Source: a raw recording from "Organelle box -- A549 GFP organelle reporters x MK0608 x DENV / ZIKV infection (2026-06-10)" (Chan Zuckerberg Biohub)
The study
Live A549 human lung adenocarcinoma cells carrying one GFP organelle marker and one mCherry virus reporter are imaged with dengue virus, Zika virus or no infection, and with MK-0608 (an inhibitor of viral genome replication) or its solvent DMSO.

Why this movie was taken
It is one field of well 011, uninfected with DMSO, a control for the infected and drug-treated wells filmed with the same marker. Top left: GFP-SEC61B (endoplasmic reticulum), a maximum projection that may not span the cells' whole depth. Top right: label-free phase, one plane. Bottom left: mCherry pAL40, a dengue infection sensor; from general knowledge, such sensors are anchored in the endoplasmic reticulum and move into the nucleus once cut by the viral protease. Bottom right: merge, GFP green, mCherry magenta. Spinning-disk confocal; 0.352 µm per pixel; 4 frames, at 0, 6, 12 and 18 h after the first. Cells can move, divide or detach unseen between frames. Contrast is fixed (gamma 0.7), bright parts can saturate, and bleaching, drift and focus are uncorrected. Nobody chose this field for what it shows.

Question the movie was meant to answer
Without virus or drug, how do the endoplasmic reticulum marker, the sensor's distribution and the cells look over 18 h, and does anything change?

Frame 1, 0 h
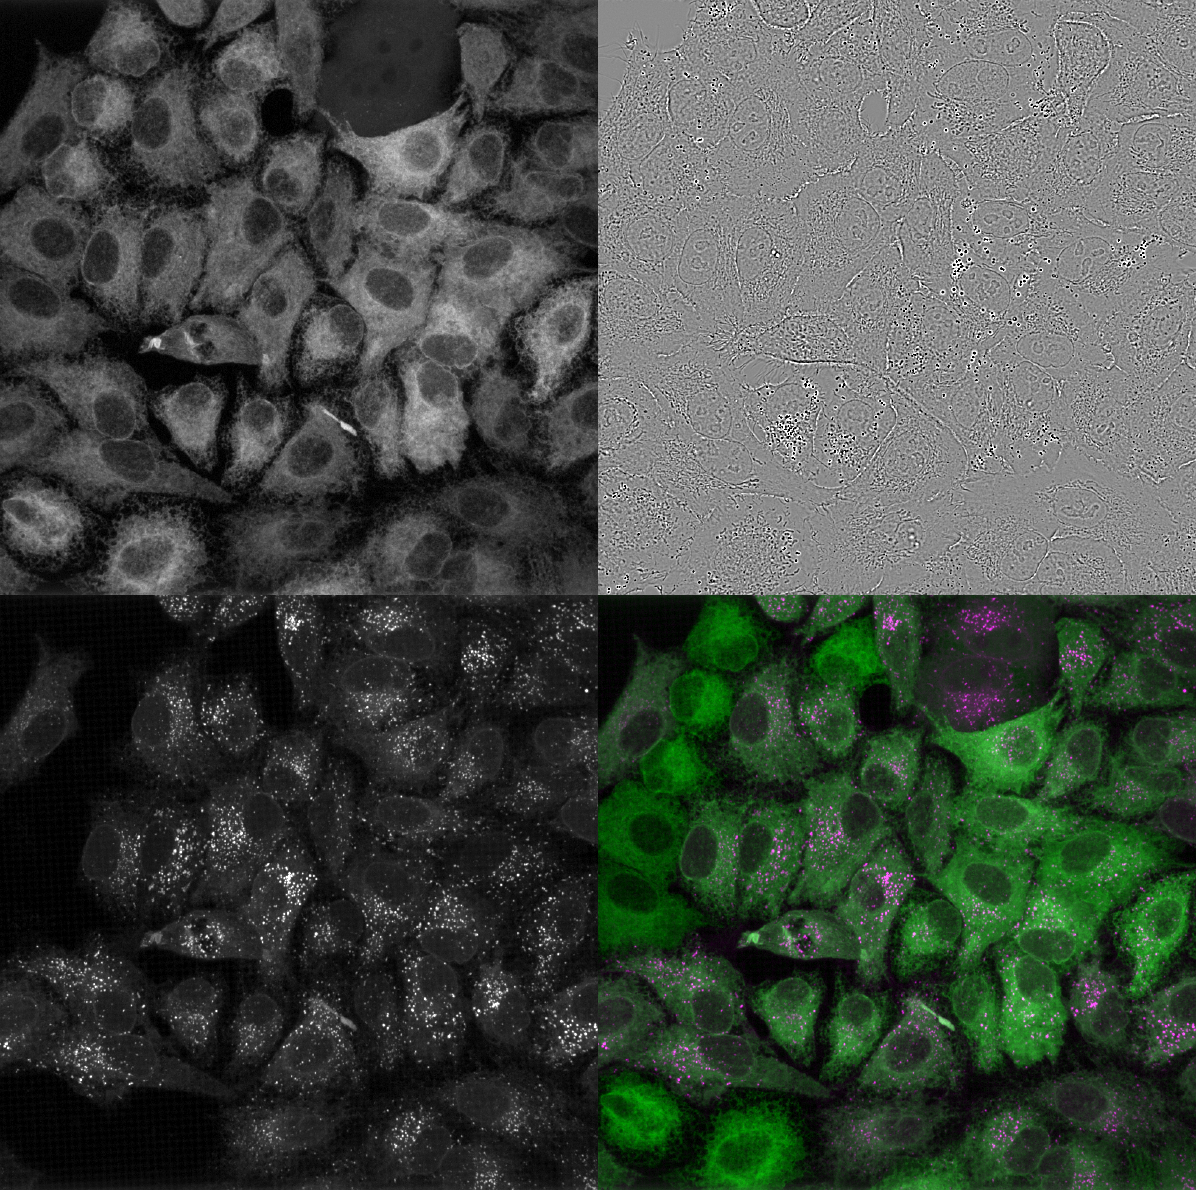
These are A549 lung epithelial cells in a near-continuous sheet. Most carry GFP on SEC61B, a subunit of the channel that passes new proteins into the endoplasmic reticulum (ER), so the marker outlines that membrane system. The second reporter should stay tethered to the ER unless dengue protease cuts it, which would release mCherry into the nucleus, as shown for a similar ER-anchored reporter (PMC9640912). With neither virus nor drug, this well tests how stable both patterns are on their own.

At the start the interphase ER looks ordinary: it is dense around the nuclei, continuous with the nuclear envelope rims, and opens into a lacy network at the thin cell margins. Expression is uneven; a patch near the top, holding two nuclei, has almost no SEC61B signal yet contains sensor, while several cells on the left have SEC61B and little or no sensor.

The sensor marks faint cytoplasm and nuclear rims, as an ER-anchored protein should, and nuclei show no filling, so there is no sign of cleavage. Its brightest signal, however, is in puncta clustered beside nuclei, probably lysosomes, where mCherry stays fluorescent (PMC3931630), or aggregates; neither is labelled here. Most cells are spread with visible nucleoli. One compact cell beside a gap has no nuclear rim, and its ER surrounds irregular dark cores with a bright fold beside them. That is probably mitosis, when the spindle and chromosomes occupy an ER-free zone (PMC9066052), although stress could also make a cell retract.

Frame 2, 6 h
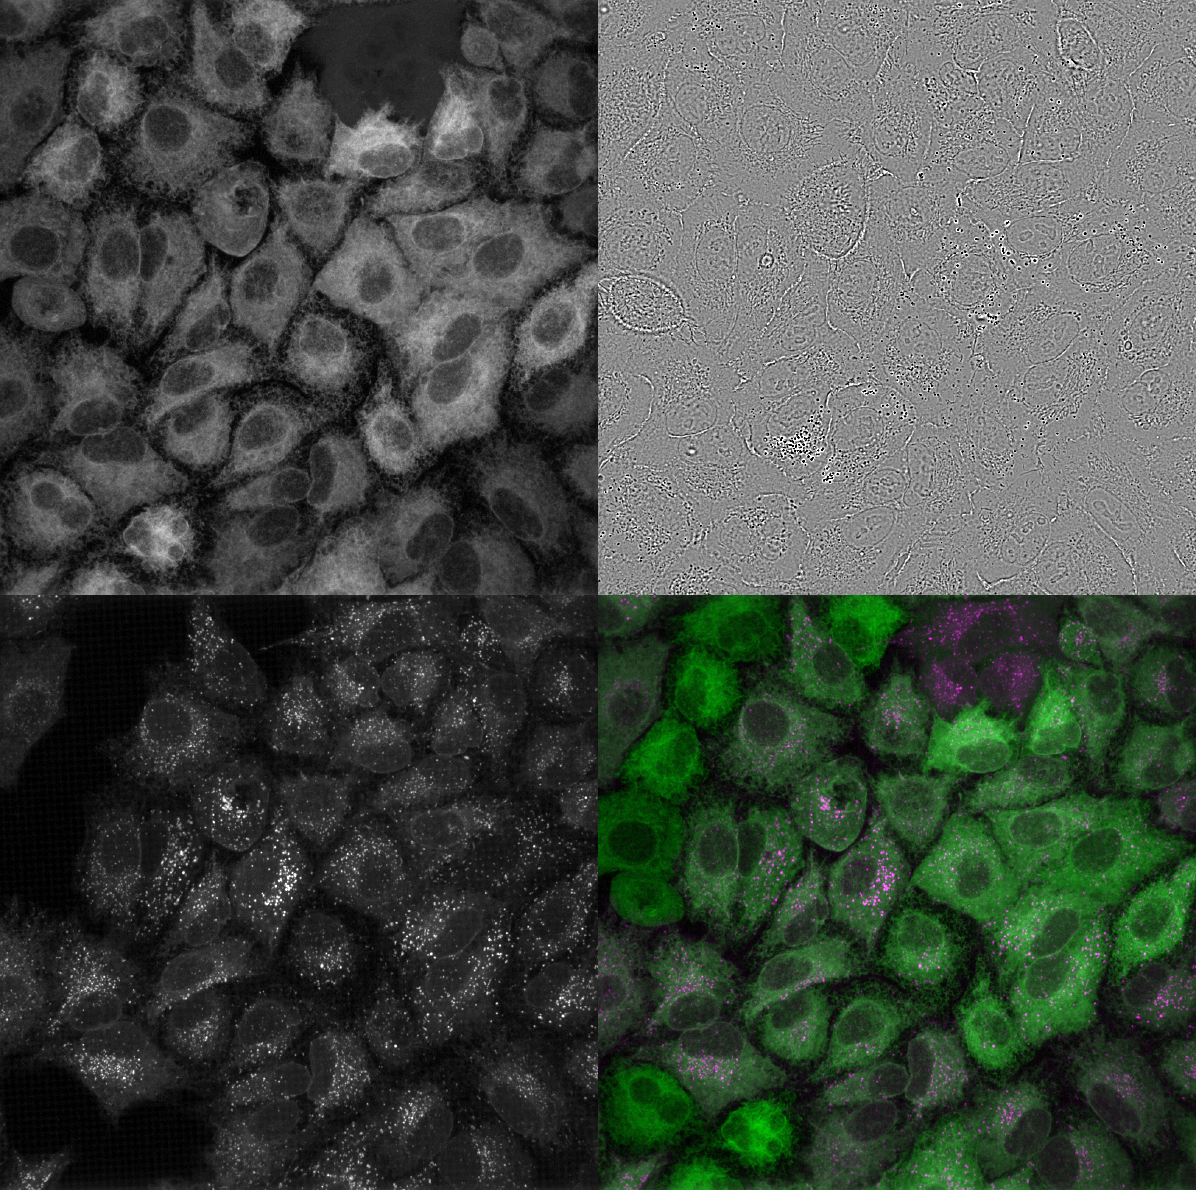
The uninfected sheet is closing its gaps and probably dividing, while its interphase ER stays ordinary: SEC61B still marks nuclear rims, dense perinuclear ER and lacy margins. Neighbouring cells have spread into the gaps. Where the compact, rimless cell lay, two spread cells with ordinary nuclei now sit, probably its daughters. Beside the SEC61B-negative patch, one exceptionally SEC61B-bright cell has been replaced by two similarly bright neighbours, again a likely division. The patch itself now shows three nuclei instead of two, two of them small and adjacent.

Two cells elsewhere have smooth, domed outlines in SEC61B and strong edges in phase. Each has ER wrapped around an irregular dark core with no nuclear rim, so both are probably mitotic, although chromosomes are not labelled. Both lie where interphase cells were before. In one, which carries sensor, puncta crowd beside the core; the other belongs to the sensor-free group.

Near the bottom, one bright cell has several nuclear compartments with their own rims, suggesting a lobed or multinucleate cell, perhaps from faulty division.

The sensor remains in faint cytoplasm, nuclear rims and juxtanuclear puncta, without nuclear filling, so this background pattern persists without infection. The brightest puncta are about a fifth dimmer, but turnover, bleaching, focus or sharing between daughters could explain that.

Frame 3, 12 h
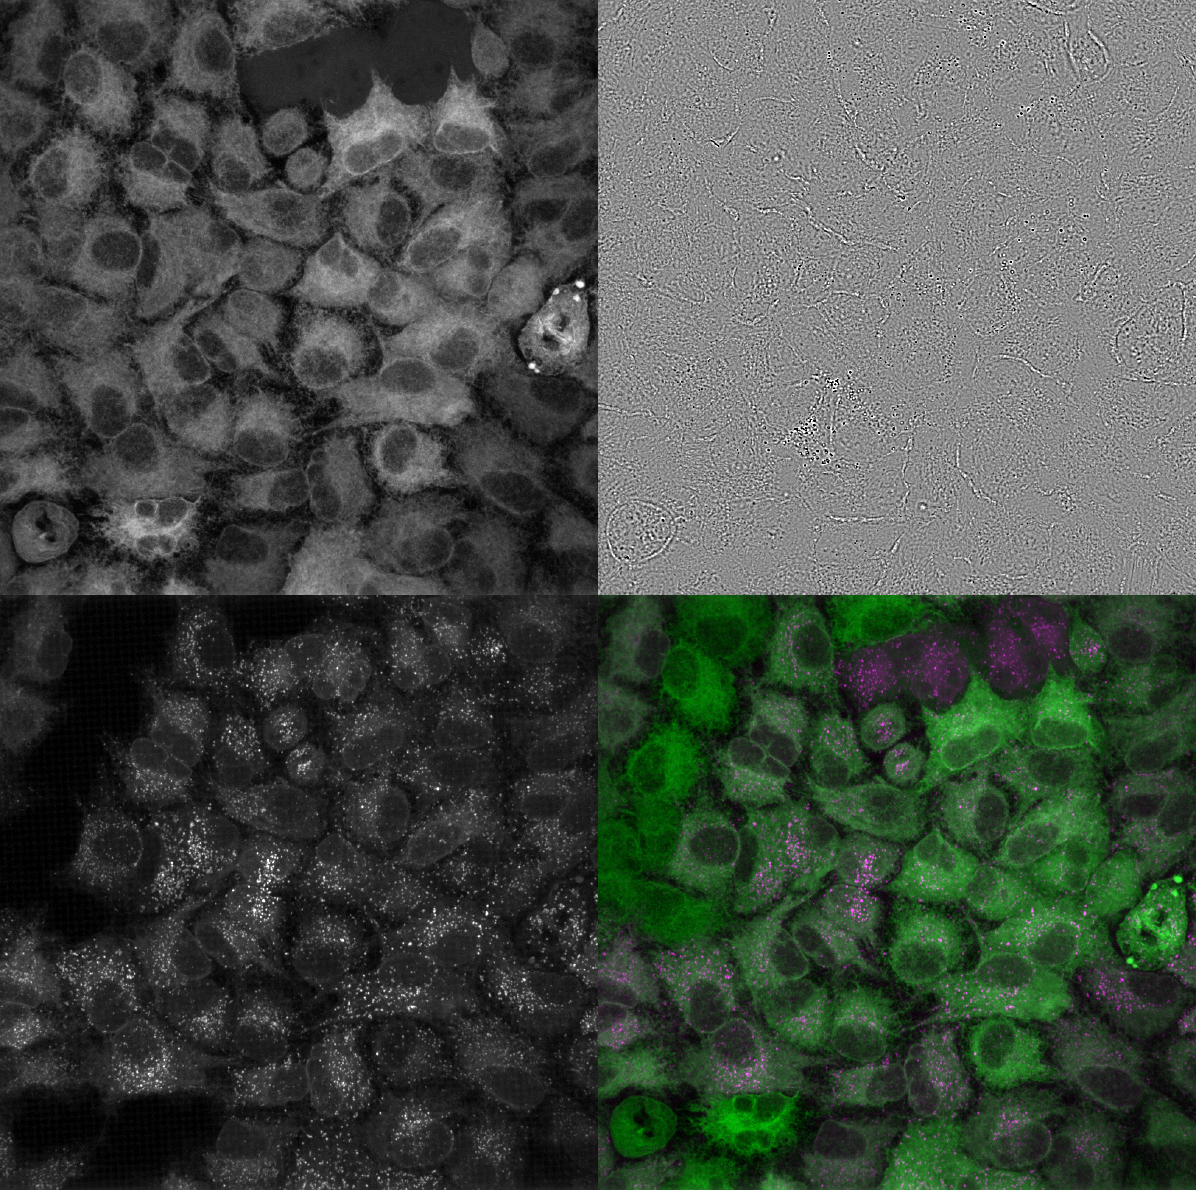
The uninfected sheet keeps dividing while neither reporter changes its basic interphase pattern. Two cells look mitotic now. At the lower left, a rounded, sensor-free cell has ER wrapped in layers around an irregular dark core, with no nuclear rim. At the right edge, a SEC61B-bright cell that was spread with a clear nuclear rim at 6 h has become compact and rimless, with bright folded ER between two ER-free areas. Its bright peripheral blobs could suggest stress, but the ER pattern favours division.

Just below the SEC61B-negative patch, two small, rounded cells of similar size sit side by side, both with clustered sensor puncta. They look like recent daughters that have not yet respread. To the left of them, two cells with closely apposed nuclei occupy the place of one large-nucleus cell, probably another completed division. Neither division was itself caught.

The SEC61B-negative patch has stretched from about 57 to 80 µm across with little gain in visible area, and now holds about four nuclei. These cells have divided, rearranged or been joined by others.

The bright cell near the bottom still has several nuclear compartments with SEC61B rims, which strengthens the multinucleate or lobed reading over a passing mitotic stage.

Elsewhere the ER keeps its nuclear rims and lacy margins. The sensor remains in cytoplasm and puncta without filling nuclei, so there is still no sign of cleavage. Weaker phase detail may simply reflect focus.

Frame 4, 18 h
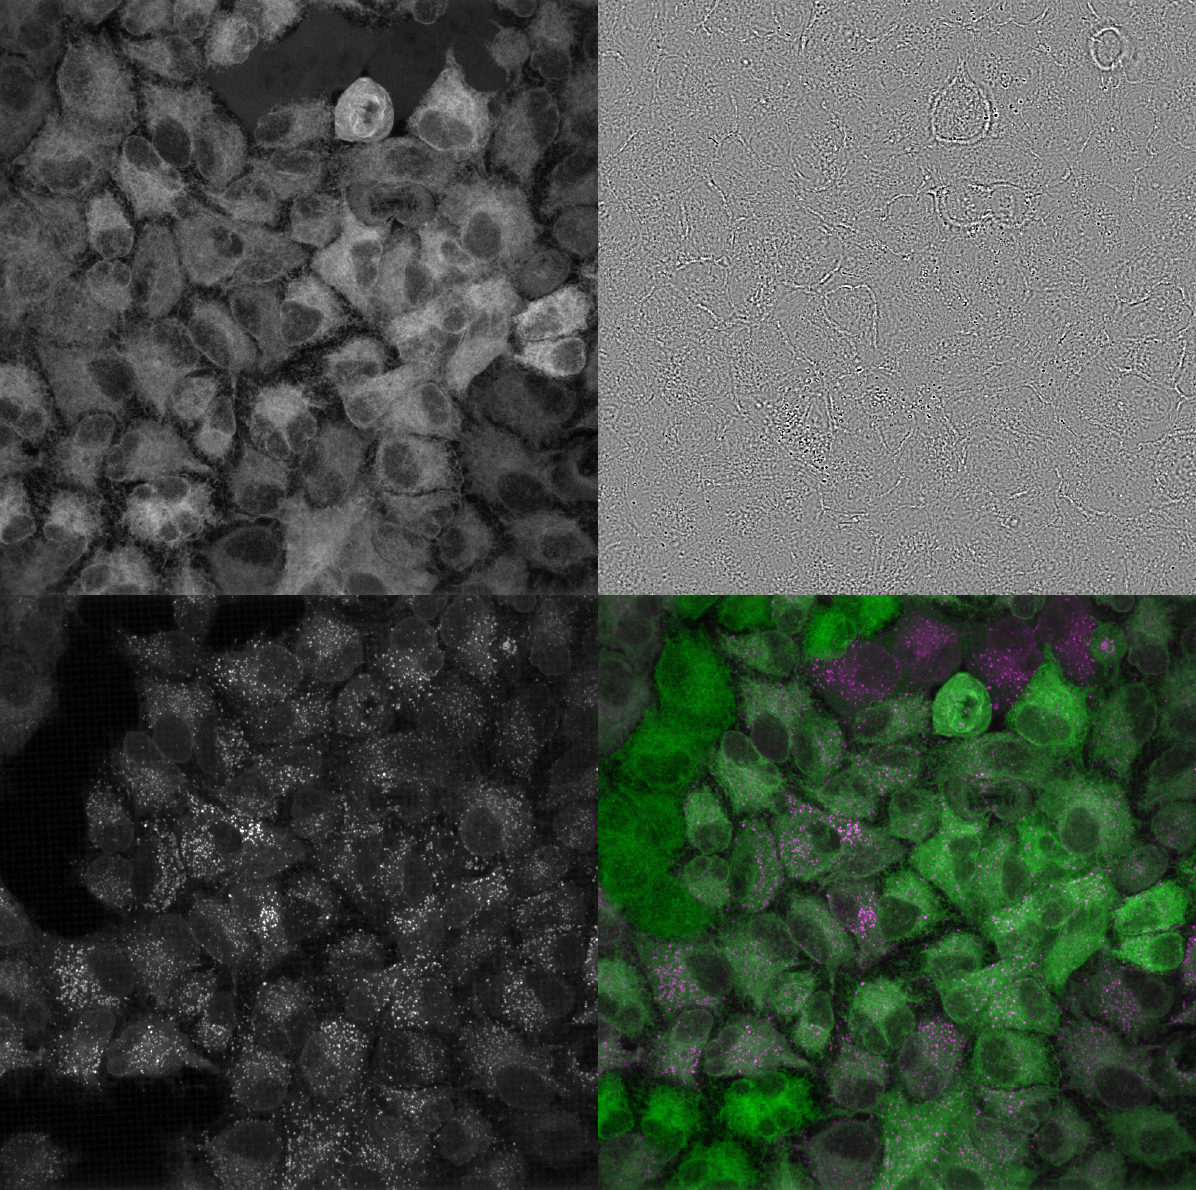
The sheet is proliferating, and its ER seems to reorganise with division rather than deteriorate. By a hand count the field now holds more than 75 nuclei, against about 50 at 0 h, though cells entering at the edges may add to this. Where the rounded, sensor-free cell lay at lower left, two spread, sensor-free cells now sit, likely its daughters. The compact right-edge cell has likewise given way to two adjoining SEC61B-bright cells with nuclei.

Below the SEC61B-negative patch, an elongated cell gives the clearest view of division. It has no nuclear rim; both reporters are depleted from its centre, which ends in dark bands about 16 µm apart that are probably separating chromosomes, and its outline is notched midway. It is probably in late anaphase, with the cleavage furrow forming. A bright, round cell above it, apparently the one that was spread with a nuclear rim at 12 h, now has ER around a dark core and is probably mitotic; a cell at the right edge, lower down, may be too. The two small rounded cells seen at 12 h are gone, and spread cells with nuclei lie in their place, as expected of respreading daughters.

The multinucleate or lobed cell persists, now more spread. Patches lacking either reporter also persist, probably lineages with stable expression differences. The sensor stays in cytoplasm, rims and puncta without filling nuclei: over 18 h, cells divide and rearrange but show no sign of cleavage.

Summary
A549 cells grow as a migrating, dividing sheet. SEC61B reports their endoplasmic reticulum (ER), which is continuous with the nuclear envelope. The mCherry sensor should stay tethered to the ER until viral protease frees it to enter nuclei. At 0 h the ER was dense around nuclei and lacy at thin margins, the sensor lay in faint cytoplasm, nuclear rims and bright juxtanuclear puncta, and one compact cell without a nuclear rim was probably mitotic. By 6 h gaps had largely closed, two cells occupied that site, and two domed cells looked mitotic. At 12 h a likely daughter pair lay below the SEC61B-negative patch, with probable mitotic cells at lower left and at the right edge. By 18 h two spread cells occupied each of those two sites, and an elongated, furrowed cell was probably in late anaphase. Nuclei rose from about 50 to more than 75 by hand count, partly perhaps by movement into the field, yet interphase ER kept its organisation and the sensor never visibly filled interphase nuclei.

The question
Largely answered for this field. All four frames show ordinary interphase ER and a sensor that stays out of nuclei, so the uninfected baseline includes cytoplasm, rims and puncta. The pattern is informative: in a dengue-infected DMSO field with the same display, sensor-filled nuclei appear by 6 h and predominate by 12–18 h. What changes here is the sheet, which rearranges and becomes more crowded, with likely mitotic cells in every frame. Rounded cells with ER around a dark core, and occasional multinucleate cells, therefore occur without virus or drug. The brightest puncta dim by about a third over 18 h while more puncta are detected, so their total signal falls only about a tenth. Sharing between daughters could contribute, but bleaching, focus and turnover cannot be separated; another field of this well and an uninfected drug-treated field also show dimming. Six-hour gaps hide most divisions and any deaths. One field cannot show whether DMSO has any effect.

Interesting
1. Bright sensor puncta persist beside nuclei without infection. They may be lysosomes, where mCherry stays fluorescent (PMC3931630), or aggregates. I am confident they persist, not of their identity. Staining LAMP1 and blocking lysosomal acidification would test this.

2. The SEC61B-negative patch held two nuclei at 0 h, three at 6 h and at least four by 12–18 h, and stretched from about 48 to 103 µm, while its visible area grew little (about 1,700 to 2,000 µm², cut by the field edge). A sensor-negative patch persisted at left. Clonal loss or silencing of single reporters would explain this. Persistence is clear; clonal growth is likely, but cells could have migrated in. Frequent imaging with lineage tracking, then sorting and genotyping the cells, would test it.

3. A bright cell near the bottom kept several nuclear compartments from 6 to 18 h, suggesting failed cytokinesis, fusion or a lobed nucleus. That it is the same cell is likely, but the cause is unknown. A DNA stain with three-dimensional imaging would separate lobes from nuclei, and imaging every few minutes could catch their origin.

